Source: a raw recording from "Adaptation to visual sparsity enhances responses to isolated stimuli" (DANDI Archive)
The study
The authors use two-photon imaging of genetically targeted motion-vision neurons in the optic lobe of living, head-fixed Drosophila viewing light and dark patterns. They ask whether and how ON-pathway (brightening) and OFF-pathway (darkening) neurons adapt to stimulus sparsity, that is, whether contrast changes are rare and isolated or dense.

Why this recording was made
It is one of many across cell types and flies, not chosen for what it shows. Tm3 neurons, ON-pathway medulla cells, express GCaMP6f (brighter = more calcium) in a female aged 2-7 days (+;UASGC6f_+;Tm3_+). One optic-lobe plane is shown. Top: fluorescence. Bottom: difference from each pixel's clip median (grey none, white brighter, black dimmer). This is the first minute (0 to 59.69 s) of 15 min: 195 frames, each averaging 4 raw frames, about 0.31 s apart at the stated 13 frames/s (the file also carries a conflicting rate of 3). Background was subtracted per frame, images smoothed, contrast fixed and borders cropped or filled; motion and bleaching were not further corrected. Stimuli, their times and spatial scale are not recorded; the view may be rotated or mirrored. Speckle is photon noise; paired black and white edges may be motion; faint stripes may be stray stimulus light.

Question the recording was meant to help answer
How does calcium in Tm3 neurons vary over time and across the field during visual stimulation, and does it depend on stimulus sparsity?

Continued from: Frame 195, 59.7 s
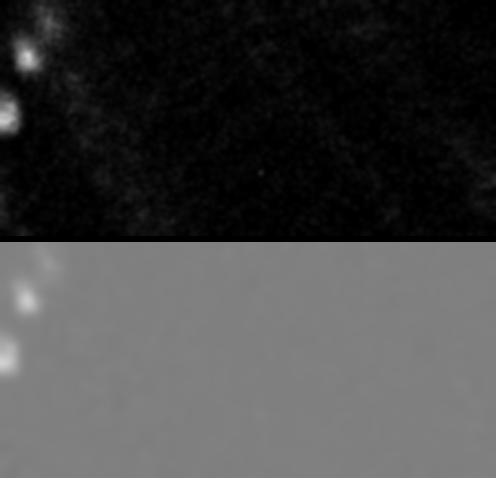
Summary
Tm3 neurons carry ON signals through the medulla column by column. From other work, brightening relieves L1's glutamatergic inhibition, with GABAergic inhibition also shaping ON responses [PMC6845231], so Tm3 depolarizes, calcium enters, and its synapses excite targets such as T4. Here Tm3 calcium rises in brief episodes across three neuropil layers and the fibres joining them. After a weak transient near 1 s, seven field-wide transients follow a regular two-second beat, peaking near 4.3, 6.5, 8.6, 10.5, 12.6, 14.5 and 16.6 s; then the neurites fall silent until about 26 s. At 26.2-28.0 s activity travels from column to column, appearing first in the probable distal layer and last in the farthest band. At 39.4-41.5 s it travels in roughly the reverse order. A nearly shared transient follows at 48.0-49.5 s, and at 56.6-58.8 s a third sweep, in two steps. Neurites lose half their calcium in under a second, whereas probable somata need two to five seconds and remain raised at 59.7 s. Mi1 neurons in another fly show the same seven-beat train, so repeated broad brightening probably drives it; moving edges probably drive the sweeps. The stimulus itself is unrecorded.

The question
The movie answers this partly. Tm3 calcium clearly varies over time: neurites are near baseline at 0.0, 20.6, 35.7 and 59.7 s and strongly active at 16.6, 27.1, 40.3 and 48.6 s. It also varies across the field, as the local onset at 26.2 s, the opposed sweeps and the handover within layers at 57.5 s show. Dependence on sparsity is not answered. Within the train, the distal rise falls by about half from the first response to the last, mostly at once, and the middle and farthest bands by about a fifth to a quarter. This fits adaptation, but also a larger first light step. Distal responses after the long silence are more than twice as large as the last in the train, yet the stimulus had probably changed too. Stimulus times, contrast and unsaturated traces are needed. Durations assume 13 frames/s, and the file's conflicting rate would lengthen them.

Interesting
1. Somata clear calcium far more slowly than neurites (29.2-39.4, 49.5-56.0 s). They may integrate recent activity, or simply have little membrane per volume and strong buffering. The difference is clear; the soma identity is probable and the cause uncertain. A membrane marker, a soma-targeted indicator and buffer measurements would test this.

2. Layer order reverses between the sweeps at 26-28 and 39-41 s. The oblique plane probably shows different columns in each layer, so retinotopic timing would explain the order better than fixed conduction delays. I am fairly confident. Single-cell labelling with edges moved in both directions would test it.

3. Two somata rise about 0.2 s apart at 40.3-40.6 s but almost together at 26.5, 48.6 and 57.5 s. They may belong to different columns, with the gap reporting edge timing. I am moderately sure, since frames are averaged and display saturates. Tracing their fibres and mapping receptive fields at faster sampling would test it.

